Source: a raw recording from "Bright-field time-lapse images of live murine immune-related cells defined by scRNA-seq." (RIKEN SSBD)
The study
The depositors filmed single live mouse cells without labels, then isolated each with an automated cell picker and assigned its type by single-cell RNA sequencing. One set covers three cell lines (T cell, leukemia, hematopoietic progenitor), the other primary blood CD4+ T, CD8+ T and B cells.

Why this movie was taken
It is one of many in a collection pairing a cell's bright-field appearance over time with its sequenced type. It was not chosen for any event and may be uneventful. This cell was typed as the leukemia line; the three lines were imaged as a mixture (inferred from the file name). Greyscale transmitted light, Nikon Ti2-E, 20x objective, one focal plane; brightness is optical contrast and depends on focus, not a reporter. 30 frames, 1 min apart, 0 to 29 min. The field is 32 x 32 µm, enlarged 4x to 0.08 µm per pixel, with fixed contrast and no frames dropped or averaged. The crop appears re-centred on the cell (inferred), so travel cannot be read from its position. No treatment or stimulus is recorded; medium, temperature and substrate are unknown.

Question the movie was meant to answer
What do the shape, outline and internal texture of this cell look like over 29 minutes, and do they change?

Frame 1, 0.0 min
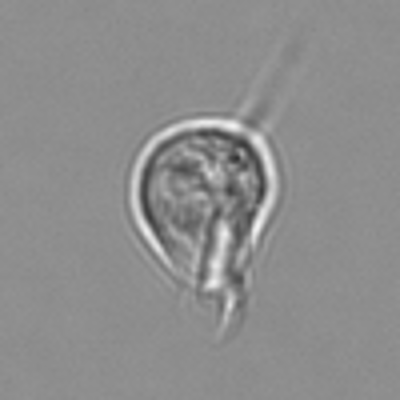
The system is a single living mouse leukemia cell, a blood-derived cell that normally grows in suspension. Beneath its membrane lies an actomyosin cortex: even tension keeps such a cell round, whereas local actin assembly pushes protrusions out and stronger contraction at one side can gather a rear tail, or uropod. The nucleus probably fills much of the body, with organelles packed around it. With no label or recorded stimulus, the movie asks how much this cell's shape and internal texture change over 29 minutes, for pairing with its sequenced identity.

At the start the cell is already asymmetric. Its body, about 11 to 12 µm wide, is smoothly rounded on one side and tapers at the other into a thin, curved tail, so tension and adhesion are probably unevenly distributed. This resembles a polarised leukocyte with a uropod, but one frame cannot show whether the cell is migrating or tethered. The rod-like structure in the taper could be a membrane fold or a thick process lying over the body. A faint, out-of-focus strand at the opposite side may be a second process or an external fibre. The continuous outline and mottled interior, with a few dense granules, suggest an intact cell, with no obvious blebbing or fragmentation; nuclear boundaries are not resolved.

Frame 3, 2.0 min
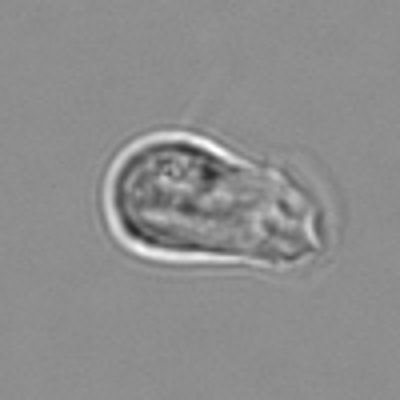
The cell rapidly repolarises: within two minutes it abandons its pointed extension and builds a protrusion on another flank. By 1 min the rod and curved tail are gone, leaving only a blunt point, while a small ruffled patch breaks the smooth outline roughly a quarter-turn away. By 2 min the body has stretched along this new axis to about 17 µm, with a smooth, rounded end opposite an irregular, folded one. The ruffled end lacks the thick refractile edge and is bordered by a faint fringe, so it is probably a thinner, actin-driven lamella or ruffle, with cortical contraction helping push cytoplasm into it.

This speed weakens the earlier uropod reading: the first taper and rod may instead have been a short-lived protrusion or membrane fold. The faint strand persists beside the rounded end, consistent with a trailing tether but not proof of one. The shape suggests a front and rear, though the re-centred crop cannot show net migration.

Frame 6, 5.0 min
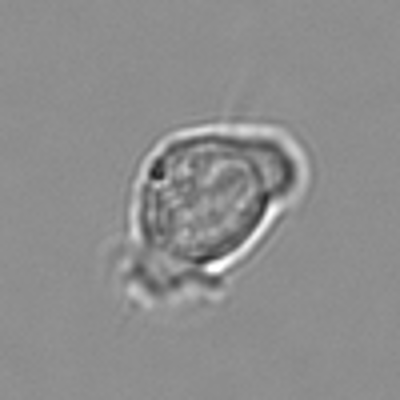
The leukemia cell dismantles its new front and starts another, so its polarity lasts only a minute or two. By 3 min the ruffled end has become a smooth, pale dome, sharply separated from the granular body. It is probably a bleb-like, pressure-filled lobe or a broad lamella that excludes organelles, although a displaced nucleus could look similar.

By 4 min the cell has rounded to about 12 µm, keeping only a small fold at one edge; cortical tension has probably drawn the lobe back in. By 5 min a ragged ruffle, probably actin-driven, emerges from another flank, while a smooth knob protrudes roughly opposite. The intervening oval, about 8 µm across, may be the nucleus, with dense granules displaced to one side.

The front-and-rear axis suggested at 2 min was therefore transient. Faint strands now appear on more than one side, weakening the trailing-tether idea. Rolling could account for some of the reorientation, but not the changing outline.

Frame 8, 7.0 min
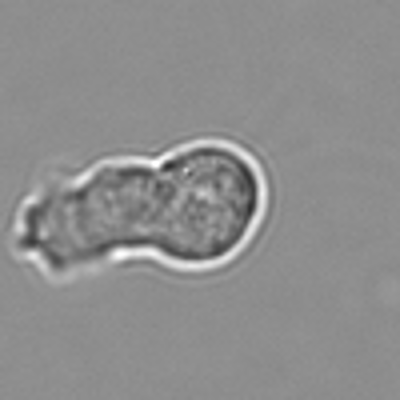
The leukemia cell now extends one protrusion for two minutes and moves cytoplasm into it, rather than abandoning it at once. By 6 min the ragged ruffle and opposite knob are gone, and the cell has pushed out a smooth, pale lobe beside the old ruffle site. By 7 min this lobe has lengthened, stretching the cell from about 16 to 20 µm. Its base has filled with mottled cytoplasm, while its tip has become thin and ragged. Cortical contraction probably drove the lobe out under pressure, with actin assembly then ruffling its leading edge.

The waist between lobe and rounded body is now indented on both sides, perhaps by a contractile cortical band or because the bulky nucleus stays behind. The nucleus is no longer distinct. Division could also give a waist, but the unequal halves and ruffled tip favour polarisation. Faint strands stay on the side away from the lobe at 6 min and, more weakly, at 7 min. They have been on much the same side since 0 min while the front moved, so they fit a tether or an outside fibre at least as well as retraction fibres made by this rear. Faint arcs and a spot beyond the rear at 7 min may belong to a second, out-of-focus object.

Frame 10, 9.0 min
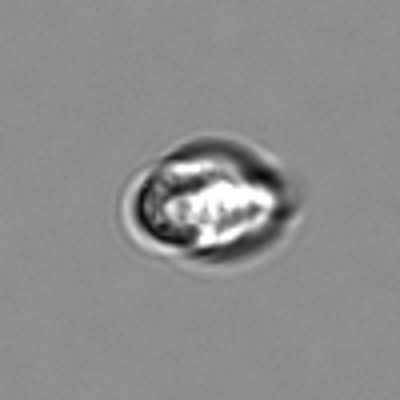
The leukemia cell first strengthens its polarity, then loses its long axis within a minute. By 8 min it stretches past 22 µm, and its front, drawn into parallel, finger-like folds that are probably actin-rich ruffles, runs out of the recorded field, so the full length is unknown. The waist becomes shallower as cytoplasm fills the lobe. A dense granule or vacuole, about 1 µm across, stands out in the rounded rear. Faint strands lie behind it, as retraction fibres from a rear being pulled forward or as a tether.

By 9 min the outline is a compact oval, roughly 14 by 11 µm, and its optics have reversed: much of the edge is dark and the centre glares, where until now the edge was bright and the interior evenly grey. In another recording from this collection, a cell piled on its neighbours looks the same, so this body has probably risen out of the focal plane as the front let go and contraction gathered the cell upright. The glare need not mean new internal contents. The one granular, focused end now lies on the side where the front had been, so the cell also swung round, or the crop moved to a neighbour. Such a switch cannot be excluded, because the cell had already drifted off-centre at 7 and 8 min. Early death is possible, but no blebbing or fragmentation is evident.

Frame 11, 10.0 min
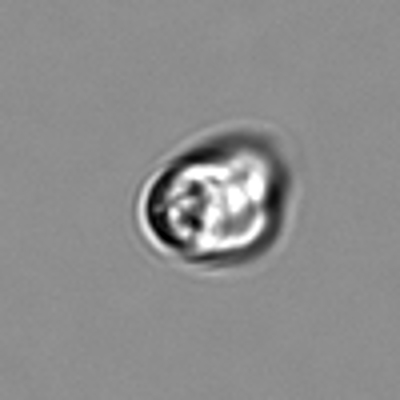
The leukemia cell stays retracted and rounds further instead of pushing out a new front, the first time its compact shape has lasted into a second frame since the long protrusion collapsed. Its outline shortens from about 14 by 11 µm to roughly 13 by 12 µm. The small point at one end is gone, and a broad, blunt shoulder now bulges beside it. Cortical tension is probably still evening out the shape, while the shoulder could be a weak new protrusion or simply the body tilting.

The interior is rearranged within the minute: the granular crescent gives way to a narrower dark rim, and two dense spots, possibly granules or vacuoles, appear just inside it. Because one end keeps a crisp edge while the other is blurred, the cell is probably thick and tilted, so rolling or refocusing could expose different contents without organelles moving far. The smooth, unbroken margin still gives no sign of blebbing or fragmentation, although it does not rule out early injury.

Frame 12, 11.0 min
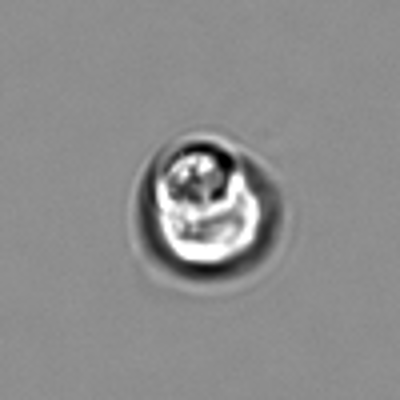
The leukemia cell continues to round up, for a third frame without a sustained front. The blunt shoulder of 10 min has shrunk to a slight corner and the outline is now nearly circular, about 11 to 12 µm across. The shoulder was therefore not the start of a lasting protrusion, and cortical tension has probably absorbed it.

The sharply focused, granular end now lies roughly a quarter-turn away and has become a distinct round lobe, 5 to 6 µm wide, nested against one edge of the blurred body. The cell is probably standing or tilted, with a narrow lobe near the focal plane and the thicker body above or below it, so rolling could explain much of the change. A constricted protrusion seen partly end-on would look like this. The mottled texture argues against a clear vacuole, but the nucleus or an engulfed body cannot be excluded. The outer margin remains continuous, with no fragmentation.

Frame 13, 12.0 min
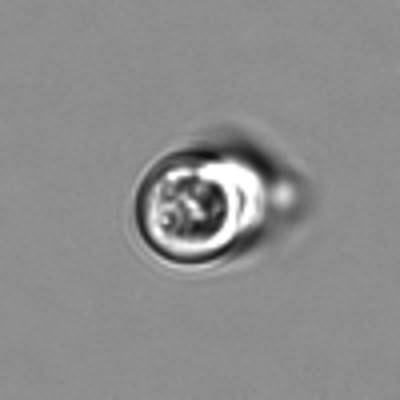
The leukemia cell breaks its near-circular shape and regains a long axis, ending the rounding seen since 9 min. The granular region itself hardly changes, about 6 µm across against 5 to 6 µm at 11 min, but it now sits inside a round, crisp-edged part of the body about 9 µm wide. A blurred, tapering part extends from the other side, making the whole about 14 µm long. The cell has probably tipped, bringing more of the body around the granular region into focus, while the taper rises out of the plane; cortical contraction pressing cytoplasm toward either end could add to this.

Because the granular region stays the same size as its surroundings change, it is more likely one part of the cell seen end-on than a lobe that grew within the minute. It may include the nucleus, with a small ring-like vacuole or granule beside it; an engulfed body is still possible. The taper holds a soft round spot, about 2 µm wide, which could be a raised protrusion tip, a small bleb or a tail knob. A single such spot does not establish apoptotic blebbing, and the focused margin remains smooth and intact.

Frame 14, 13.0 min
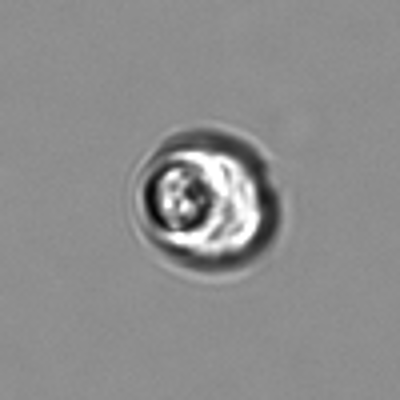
The leukemia cell gives up its new long axis within a minute and returns to a compact, nearly round shape about 11 to 12 µm across, so the elongation at 12 min was a brief interruption of rounding rather than its end. The blurred taper and its soft round spot are gone from the outline, leaving a shallow notch on that flank. Cortical contraction probably drew the taper in, with the notch marking a fold where membrane was gathered, although tilting could also have hidden the taper beneath or above the body. A very faint, blurred spot, about 2 µm wide, now lies just outside the cell on the same general side. It could be the raised tip of a process, passing debris or a small shed piece, so the spot in the taper cannot simply be called retracted.

The granular region keeps its width of 5 to 6 µm and has moved to the edge opposite the notch, much as it sat at an edge at 11 min. A constant size with a changing position favours the cell rocking through the focal plane over growth or emptying of a lobe. Faint streaks across the rest of the body may be surface folds. The outer margin stays continuous, and the main body does not break up.

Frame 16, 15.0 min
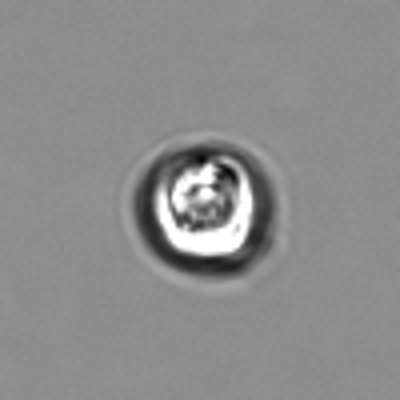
The leukemia cell briefly reopens a protrusive site, then smooths it away, without regaining a long axis. At 14 min its notched flank swells into two blurred bumps with a cleft between them, while the opposite side becomes a crisp body about 9 to 10 µm across; the cell as a whole is scarcely longer than at 13 min. By 15 min it is again nearly round, about 11 µm wide, with only a slight corner. Local actin assembly or weak, bleb-like pressure probably raised the bumps, and cortical contraction then drew them in. The notch at 13 min may therefore have marked a still-active site, not just leftover folded membrane.

The focused granular region, about 6 µm wide, now lies near the middle of the outline, only about 1 µm off-centre and toward a different flank from 13 min, when it touched the edge. A fixed end of the cell would shift like this if the cell stood on it and tipped upright. Its repeated appearance at the same size suggests a lasting part of the cell, possibly nucleus-containing. Reversible bumps and an unbroken margin still favour a living cell over fragmentation.

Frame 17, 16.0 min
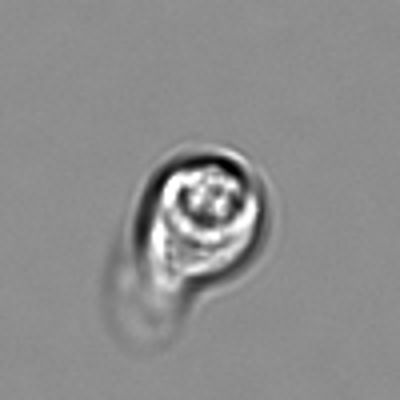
The leukemia cell breaks out of its rounded state and pushes a large protrusion from the flank opposite its granular lobe, stretching from about 11 to roughly 18 µm within a minute. The protrusion is a rounded, faint lobe, about 6 µm wide, joined to the body through a tapering neck. Cortical contraction probably squeezed cytoplasm through a weaker or locally remodelled stretch of cortex, with actin assembly possibly helping. It did not grow from the slight corner seen at 15 min. Its blur suggests it projects above or below the focal plane, so tipping may have exposed part of it.

The ring-like region, about 5 to 6 µm across, stays near the same edge, strengthening the view that it is a lasting part of the cell, possibly nuclear. Streaks between it and the neck may be membrane folds or cytoplasm drawn toward the protrusion. The weaker central glare suggests a thinner body, as expected if volume moved outward. This renewed, connected extension further weakens the early-death reading, although a large bleb remains possible.

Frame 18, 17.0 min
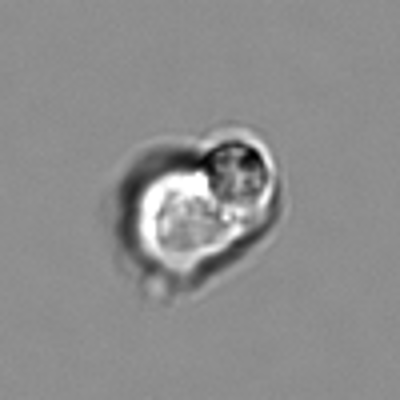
The leukemia cell pulls in its large protrusion within a minute, so the 16 min extension was as short-lived as earlier ones, and its granular lobe now stands clear at the opposite end. Only a soft knob, about 2 µm wide, remains near the old neck. It is probably the protrusion's retracting tip or a small bleb, and resembles the spot opposite the granular lobe at 12 min.

The lobe, about 5 µm across, projects from the body's outline, with a sharp cleft on one side and continuous cytoplasm with small granules on the other. It has nearly the size of the ring-like region of 16 min and lies on the same side, so it is probably that region seen more in profile as the cell tilts, although contraction emptying the first protrusion may also have pushed contents this way. The body now shows its own mottled area, 5 to 6 µm wide, which weakens the earlier suggestion that the lobe holds the nucleus; the lobe may instead be an organelle-filled protrusion. An attached second cell or fragment remains possible, and one such lobe does not establish apoptosis.

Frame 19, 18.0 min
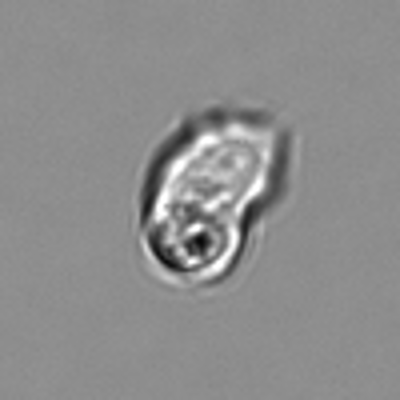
The leukemia cell stretches again, and its two-part shape merges into one elongated body about 14 µm long and 8 to 9 µm wide. The sharp cleft and small knob of 17 min are gone, and mottled cytoplasm runs unbroken from a rounded, focused end, about 7 µm wide, into a softer, angular opposite end. This continuity weakens the attached-cell or fragment reading. Cortical contraction probably reopened the neck and spread the contents along the new axis, leaving a shallow indentation on one flank.

The focused end now lies nearly opposite the old lobe, so the cell either swung around or drew that lobe in and rounded up elsewhere. The focused lobe may therefore not be one lasting structure, as earlier notes proposed. Weaker glare suggests a thinner, flatter body, exposing a mottled oval, possibly the nucleus. A dense spot about 2 µm across in the rounded end may be a vacuole or granule cluster, newly formed or newly in focus.

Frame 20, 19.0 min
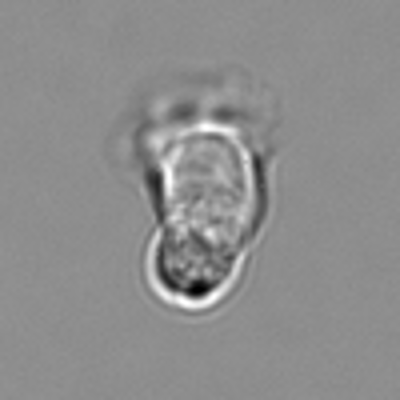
The leukemia cell keeps its long axis for a second frame and develops the clearest front and rear since 8 min. The angular end of 18 min now carries a faint, scalloped skirt, about 14 µm wide and 4 to 5 µm deep, probably thin actin-driven ruffles raised above or below the focal plane. With them the cell spans about 19 µm, although its denser body remains near 14 µm. Several overlapping folds fit ruffling better than a single pressure-filled bleb.

Behind the skirt, a smooth-fronted pale region about 6 µm wide is probably the nucleus, while coarse granules collect in the rounded rear, below a waist now indented on both sides. Migrating leukocytes often carry the nucleus forward and organelles behind, so this layout fits polarisation, though net travel cannot be read here. The dense spot now lies against the rear margin, suggesting a granule or vacuole carried backward, although focus or a membrane fold could produce it.

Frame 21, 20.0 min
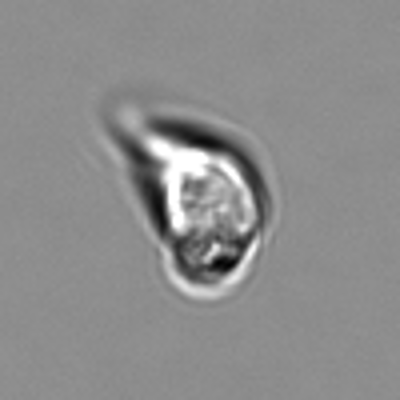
The leukemia cell keeps its long axis for a third frame but loses its broad front: within a minute the scalloped skirt is replaced by one tapered projection at its corner, about 6 to 7 µm long. The cell still spans about 17 to 18 µm, while its rounded granular end stays in place and the waist becomes shallower. Most of the ruffles probably folded back as their actin disassembled, and contraction gathered the remaining membrane and cytoplasm into the taper. Strong contrast at its base fits thicker, raised material lensing light.

The taper resembles the one at 0 min, so it could be a narrowed front, a collapsing ruffle or a tail still attached at its tip; the front-and-rear assignment at 19 min is therefore less secure. The pale, probably nuclear region now looks mottled and less distinct. The dense spot sits about 1 to 2 µm inside the rounded margin, which favours an internal granule or vacuole over a fold at the edge, although tilting could also shift it.

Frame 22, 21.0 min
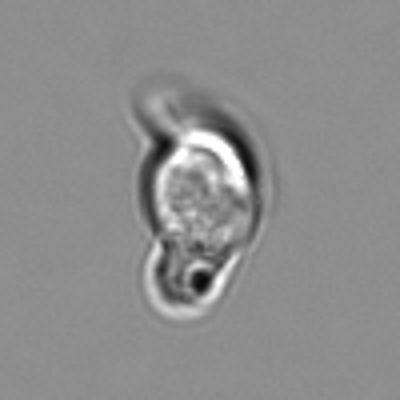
The leukemia cell keeps its long axis for a fourth frame while reshaping both ends, so this polarity is now outlasting most earlier episodes. The taper of 20 min has broadened into a soft, blurred lobe about 6 µm wide, set off by a cleft on one flank. Its quick widening makes a fixed, stretched tail less likely and fits renewed actin ruffling or cytoplasm pushed into a raised front.

At the other end, the granular lobe lengthens from about 4 to 6 µm, and the waist sharpens again. A contractile cortical band may be squeezing there, or the bulky mottled oval in front, probably the nucleus, may be too wide to follow. The lobe could therefore be a uropod-like rear, although tilting may expose more of it.

The dense spot is now a round body just under 2 µm across with a pale rim, still inside the margin. This supports a discrete vacuole or droplet rather than a fold or granule cluster, though sharper focus could account for its new shape.

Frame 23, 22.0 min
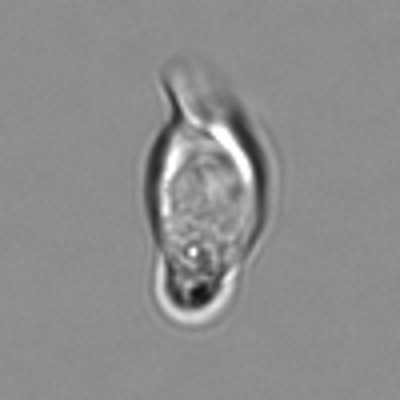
The leukemia cell keeps its axis for a fifth frame and straightens along it, lengthening from about 20 to 21 µm as front, body and rear come into line. The blurred front lobe, bent to one side at 21 min, becomes a narrower, streaked projection about 5 µm wide with one sharp edge. It is probably a folded, actin-rich ruffle sheet seen partly edge-on, since a pressure-filled bleb should look smoother.

The waist shallows and the rear narrows from roughly 7 to 6 µm, so granular cytoplasm now runs continuously into the body. A contractile band there has probably relaxed, or rear contraction is pressing contents forward. The mottled oval, probably the nucleus, stays in front of the granules, about 6 to 7 µm wide.

The dense body remains in the rear but loses its pale rim and round outline, so the discrete-vacuole reading is less secure; focus could explain this. A small refractile spot near the waist may be a droplet or granule newly in focus.

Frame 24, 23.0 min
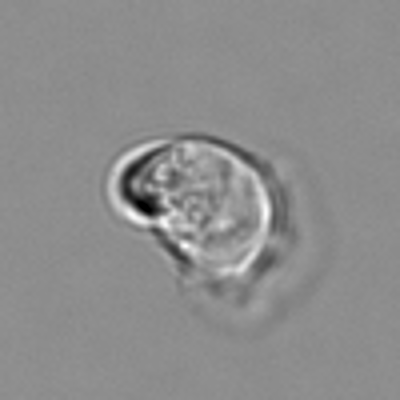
The leukemia cell keeps its front-to-rear order for a sixth frame but bends and swings its axis by roughly a quarter-turn or more, trading its narrow front for a broad one. The streaked projection of 22 min gives way to a faint, curved skirt, 4 to 5 µm deep, wrapping the pale end of the body. This is probably a thin actin-rich lamella lying out of focus, like the skirt at 19 min. The whole cell shortens from about 21 to 18 µm, so cortical contraction probably drew the body in as the front spread.

The rear is now a blunt, dark-rimmed cap with a cleft on one flank only. Stronger contraction on that side could bend the cell and steer it, although passive swinging or rolling could also turn it. Granules still lie between the cap and a smoother region that is probably the nucleus. The dense body now sits at the cap's margin beside the cleft, so an internal vacuole and a thick membrane fold both remain possible.

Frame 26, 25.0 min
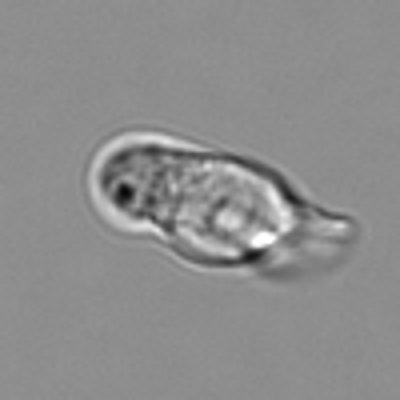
The leukemia cell straightens again while keeping its granular rear, so front-to-rear order now spans eight frames even as the front keeps moving. At 24 min the body also settles back toward the focal plane: its margin thins, the central glare goes and fine granules resolve along its length, so it has probably flattened or tipped down after minutes of standing out of focus. By 25 min the forward end is partly out of focus again. At 24 min the skirt has slid from the pale end to one flank, about 14 µm long, and a thin spike, roughly 3 µm long, marks its forward corner. By 25 min the flank is smooth and a streaked sheet extends about 5 µm from the end, with the spike's position now forming one edge. Actin assembly probably shifted along the margin while the flank folded back, although rolling could also swing the skirt around. The cell lengthens from about 18 to 21 µm, and the one-sided cleft opens into a shallow waist.

The dense body stands clear of the rear margin by 25 min, weakening the membrane-fold reading and favouring a vacuole or dense granule. A pale-centred ring about 3 µm wide appears in the probable nuclear region; it could be a nucleolus, a vacuole or an overlying fold. The bright patch at the sheet's base is probably thick, folded membrane.

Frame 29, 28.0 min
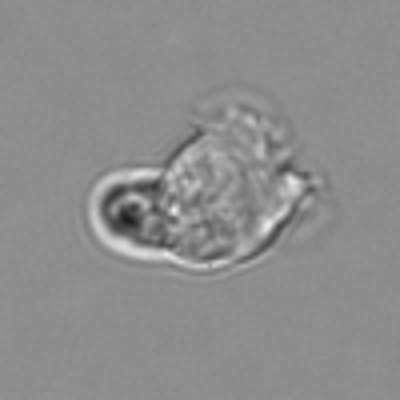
The leukemia cell keeps its granular rear, extending front-to-rear order to eleven frames, while its front broadens and then divides. At 26 min the streaked sheet has shrunk to thin folds at the tip. By 27 min it has opened into a ragged margin about 10 µm wide, bearing thin spikes that are probably actin-bundled filopodia or ruffles seen edge-on. By 28 min the main ruffle lies on one flank and a smaller point remains at the other corner, with a notch between them. Two actin-rich fronts probably now compete, and the stronger may steer the cell.

The body flattens or comes into focus, showing fine granules throughout, while the rear narrows into a knob about 6 µm long behind a sharp waist. This fits a contractile uropod, with the bulky nucleus held in front. The dense body stays in the rear but blurs into a patch capped by a pale arc, so a granule cluster is possible again. The 25 min ring is gone by 26 min, making a fold or focus effect likelier than a nucleolus.

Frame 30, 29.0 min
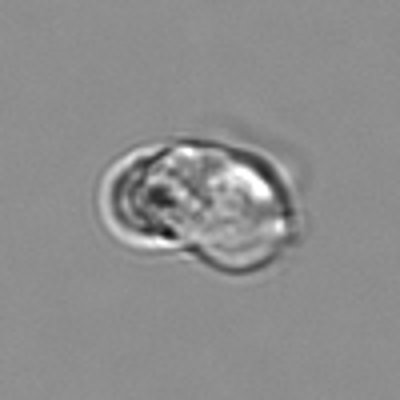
The leukemia cell pulls in both competing fronts within a minute, so neither wins, and it shortens from about 19 to 16 µm. The ragged ruffle gives way to a smooth, thick-edged margin, and only a small refractile point remains near the other corner. The ruffles' actin probably disassembled as cortical contraction gathered the body, and the stronger contrast fits a thicker cell.

On one flank, a smooth, granule-free crescent about 7 µm wide and 2 µm deep now bulges beyond a faint inner arc. This is probably a bleb, with membrane lifted off the older cortex, though a lamella or fold could look similar. The rear knob merges more broadly with the body, leaving a cleft mainly on one side, and nested arcs at its end suggest folded membrane. The dense body lies deeper, about 3 µm inside the margin, favouring an internal granule cluster or vacuole.

Granules remain rearward, so front-to-rear order may span twelve frames. Across 29 minutes, shape and visible texture change repeatedly, without fragmentation or completed division.

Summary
This leukemia cell behaves as a contractile, motile-looking leukocyte whose cortex repeatedly remodels. Actin assembly probably spreads ruffles, pressure pushes out smooth lobes, and actomyosin contraction draws both back in; none of these molecules was labelled.

From 0 to 5 min the cell changed axis almost every minute, losing its tail and rod by 1 min and forming new lobes and ruffles on other flanks. From 6 to 8 min it sustained one protrusion, stretching past 22 µm and out of the field at 8 min. At 9 min it was a compact oval and most of its body had left the focal plane, probably by rearing up. Until 17 min it was mostly compact, 11 to 14 µm, broken by short extensions at 12 and 16 min, with one granular region of 5 to 6 µm in focus at most times. From 18 min its order steadied: granules and a dense body stayed in a rounded rear, a smoother, probably nuclear region lay ahead, and fronts changed repeatedly. The body settled back toward focus at 24 min. At 29 min it shortened to about 16 µm with a bleb-like bulge. It neither fragmented nor completed division. The 9 min jump followed two frames in which the cell lay off-centre, so a switch to a neighbouring cell is not excluded.

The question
The cell's shape, outline and visible texture all change, often within a minute. Its shape ranges from nearly round (11, 13 and 15 min) to elongated, about 21 µm at 22 and 25 min and at least 22 µm at 8 min. Its outline is smooth where rounded but ruffled, scalloped or spiked at protrusions (2, 19 and 27 min), with a waist at 7, 21 and 28 min. Its interior shows fine mottling, rearward granules and a dense body, clearest at 21 min.

The movie answers clearly for shape and outline in the focal plane, but only partly for texture: from 9 to 23 min much of the body lies out of focus, so internal contrast and projected size both depend on tilt. One cell cannot show whether this behaviour typifies the leukemia line, though two other recordings typed as this line also push out and withdraw ruffles, one of them from a mostly round body.

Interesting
1. Polarity seems to become longer-lived. Early axes last one to three frames, whereas granular-rear order spans about twelve from 18 min. The cell may have stabilised a contractile rear or gained adhesion. However, a front and rear could have been hidden from 9 to 17 min if the cell stood on end, and continuity across 9 min is not certain. Confidence is low to moderate for the change and low for its cause. Track many cells in three dimensions with actin and myosin reporters, with and without ROCK inhibition.

2. A dense body stays with the rear. It is round and rimmed at 21 min, and a dense patch is still there at 29 min. A smaller dense granule, about 1 µm, is visible at 1, 5 and 8 min, but nothing links the two. The body could be a vacuole, lipid droplet or granule cluster carried with the uropod. Confidence is moderate that it is internal and low for its identity. Use lysosome and lipid dyes with z-stacks.

3. The cell seems to mix protrusion types: folded ruffles at 19 and 27 min, smooth lobes at 6 and 16 min, and a bleb-like crescent at 29 min. It may switch between actin-driven and pressure-driven extension. Confidence is low to moderate. Image membrane and F-actin together at second intervals, adding Arp2/3 or myosin inhibitors.

